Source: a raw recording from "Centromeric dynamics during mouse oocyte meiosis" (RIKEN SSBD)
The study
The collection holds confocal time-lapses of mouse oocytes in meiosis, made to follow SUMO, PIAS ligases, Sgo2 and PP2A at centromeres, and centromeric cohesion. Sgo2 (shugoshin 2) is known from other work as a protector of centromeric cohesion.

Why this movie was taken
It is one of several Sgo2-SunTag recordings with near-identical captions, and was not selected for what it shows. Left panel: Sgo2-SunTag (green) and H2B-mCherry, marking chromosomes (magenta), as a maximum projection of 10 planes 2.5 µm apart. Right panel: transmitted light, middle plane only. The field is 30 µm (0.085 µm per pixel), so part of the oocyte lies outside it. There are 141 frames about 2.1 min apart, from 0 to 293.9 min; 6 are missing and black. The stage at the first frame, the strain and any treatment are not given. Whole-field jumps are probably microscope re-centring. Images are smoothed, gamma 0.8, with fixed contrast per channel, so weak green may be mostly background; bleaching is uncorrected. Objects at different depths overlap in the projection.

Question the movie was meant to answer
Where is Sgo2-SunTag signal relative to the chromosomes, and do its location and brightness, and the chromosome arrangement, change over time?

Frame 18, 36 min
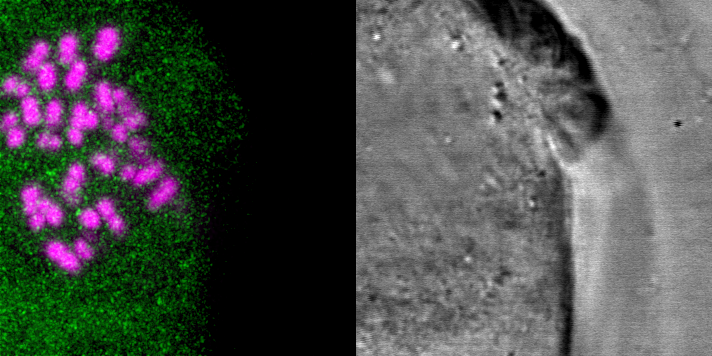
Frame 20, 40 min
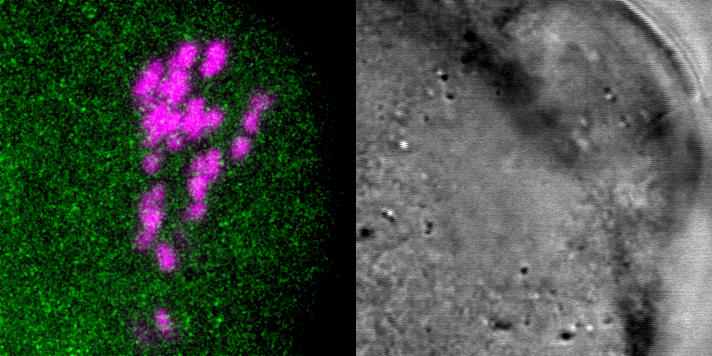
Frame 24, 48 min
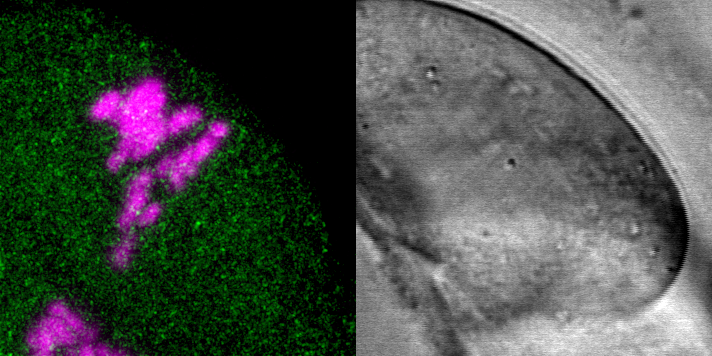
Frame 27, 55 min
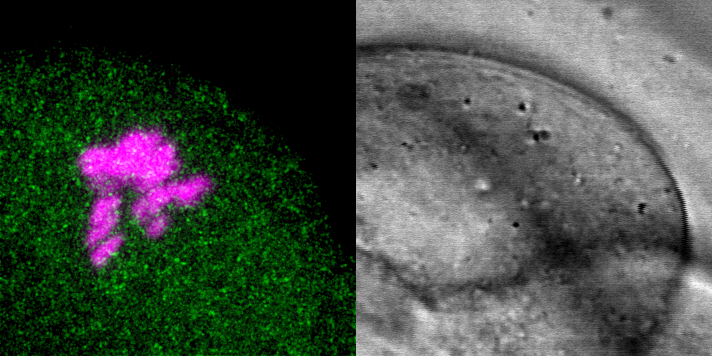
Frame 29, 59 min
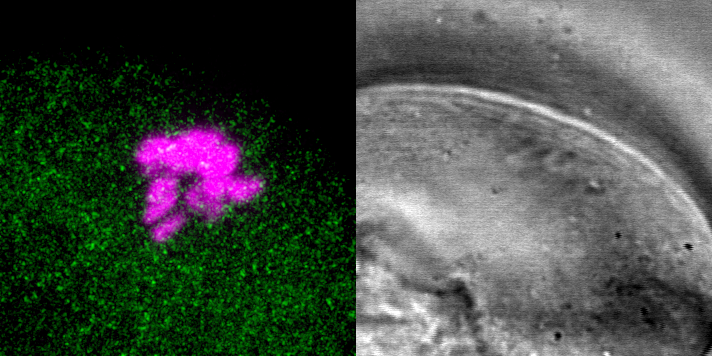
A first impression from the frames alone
The compartment made at division is very large for a polar body, suggesting near-equal or misplaced cytokinesis. Seen: a rounded lobe bulges at 36 min, has a sharp membrane by 42 min, and is separated by a fold at 48-55 min. At 118-134 min the followed set sits in an ovoid compartment with a smooth inner boundary and a width of roughly 26 µm. It is at least 29 µm across at 210 min. Established: a normal mouse first polar body is much smaller than the oocyte, and oversized ones arise when anaphase spindle migration or cortical protrusion fails. Inference: the furrow cut far from the cortex, so the followed chromosomes may lie in an oversized polar body and not in the egg. That would change how every later event is read.

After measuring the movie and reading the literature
Followed chromosomes probably sit in a polar body
In this one movie the camera probably follows, after the first division, the chromosomes in the smaller daughter cell (the polar body) and not those in the egg; that cell looks normal in width to moderately oversized, and nothing measured supports a near-equal division, although neither the whole egg nor the third dimension was imaged.

At the first meiotic division a mouse oocyte normally buds off a small polar body. The first reader saw a big lobe and suggested that the tracked chromosomes lie in an oversized polar body made by misplaced or near-equal cytokinesis. The decisive tests, a whole-oocyte view and a three-dimensional size of both daughters, cannot be run on this 30 µm field, and the evidence is one division in one movie.

The lobe is real. It bulges at frame 18, is membrane-bounded by frames 21-22 and cut off by a fold by frames 24-27. The followed chromosomes lie inside it and the sister set outside. Frame-to-frame overlap shows that the same set is followed afterwards, with one missing frame at the fold.

The compartment measures about 26 x 33 µm at frame 58 and about 29 x 35 µm or more later; its long axis is weakly bounded. The oocyte was about 61-67 µm across, extrapolated from a short arc. Projection could have misled in two ways. A cap of a larger cell would look small, but the projected green edge mostly matches the single-plane edge on the free side, and other labelled cytoplasm abuts the opposite side. A change of section level could explain the apparent widening; that is not separated.

The claim of exceptional size fails. Published normal polar bodies are 41-43% of the oocyte diameter wide, and only those over 50% count as large (PMC7341875). The quoted 26 µm is 38-42%. Only the long axis reaches 49-57%, and some fits put it lower. Ellipsoid volumes are 5-23% of the oocyte with an assumed third axis, against about 7% for a normal-width sphere.

The cause is untested. In untreated oocytes, spindles near the cortex but not perpendicular to it can cleave too symmetrically (PMC6168559). Here the separated sets lie about 46-59 degrees from the cortical normal at frames 24-25, with the sister set clipped. An earlier near-tangential value did not survive a control: the same method on an undivided plate in L8 returned the plate direction. Two of three siblings, L17 and L21, part roughly parallel to the cortex; L8 parts near-perpendicular. None shows a whole daughter.

So later events in this movie probably concern polar-body chromosomes (about 75%, inferred). An oversized polar body is about 45%, a normal one about 30%, a near-equal division about 10%. The source paper could not be opened. The kind of event is already known; what remains is a caution about reading this recording.

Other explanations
1. Polar body of normal size, spread along the egg surface: about 30%. For: the minor axis is 38-42% of oocyte diameter, the published normal mean; lobe height 17 µm; the long axis could be as short as 27-29 µm in leave-one-out fits. Against: most long-axis estimates are 32 µm or more, and later sections are wider.
2. Near-equal division: about 10%. For: reported for non-perpendicular cortical spindles (PMC6168559). Against: fitted volumes are 5-23%, not about 50%; it needs a much longer unseen axis.
3. The followed cell is the main egg: about 10%. For: sister never imaged whole; focus or view changes at frames 25-29, where one frame is missing. Against: the set is inside the lobe beforehand and is followed through.
4. Section near the top of a larger cell, or another imaging artefact: about 5%. Against: a check.
Apparent widening from 26 to 33 µm may come from section level or rotation; not separated.

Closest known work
Nearest: PMC6168559 (passages read). In untreated mouse oocytes, cortical spindles more than 10 degrees from perpendicular at anaphase furrow early and divide near-symmetrically unless post-anaphase migration and protrusion occur; mean midzone depth 7.1 µm against 23.8 µm for perpendicular ones. Same: possibly oblique division near the cortex (set midpoint about 12 µm deep). Differs: whole oocytes with measured polar bodies; here orientation is not firmly measured and the fitted daughter is clearly unequal.
PMC7341875 (passages read): normal polar-body width 41-43% of oocyte diameter, large defined as over 50%, deep unilateral furrowing after Nampt depletion. Same: source of the size rule; more than 85% of its controls were below 50%, so some controls exceed it. Differs: perturbed oocytes.
PMC3256179, PMC4074394, PMC8962687 (not opened; abstracts): similar-sized daughters after raised cAMP; large polar bodies after DMSO or LRRK2 depletion.
Left as new: nothing about the division itself; only the caution that this recording may follow polar-body chromosomes.

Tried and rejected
Automatic circle fits to the green outline were unstable (radii 2-30 µm in one movie) and dropped. H2B-registered mosaics gave a mostly closed ovoid, but late registration fell to 0.34, so they are only support. L8 ring diameters of 18.6 and 29.5 µm two frames apart reflect a focus change and cannot serve as a normal reference. The L21 cortex circle (87 µm, four points) and the L8 one (91 µm) are too short as arcs for sizes. Two-cluster anaphase axes in L16 frames 16-17 were withdrawn as evidence of a tangential spindle after the L8 frame-115 control; frames 18-23 gave unequal or clipped sets.

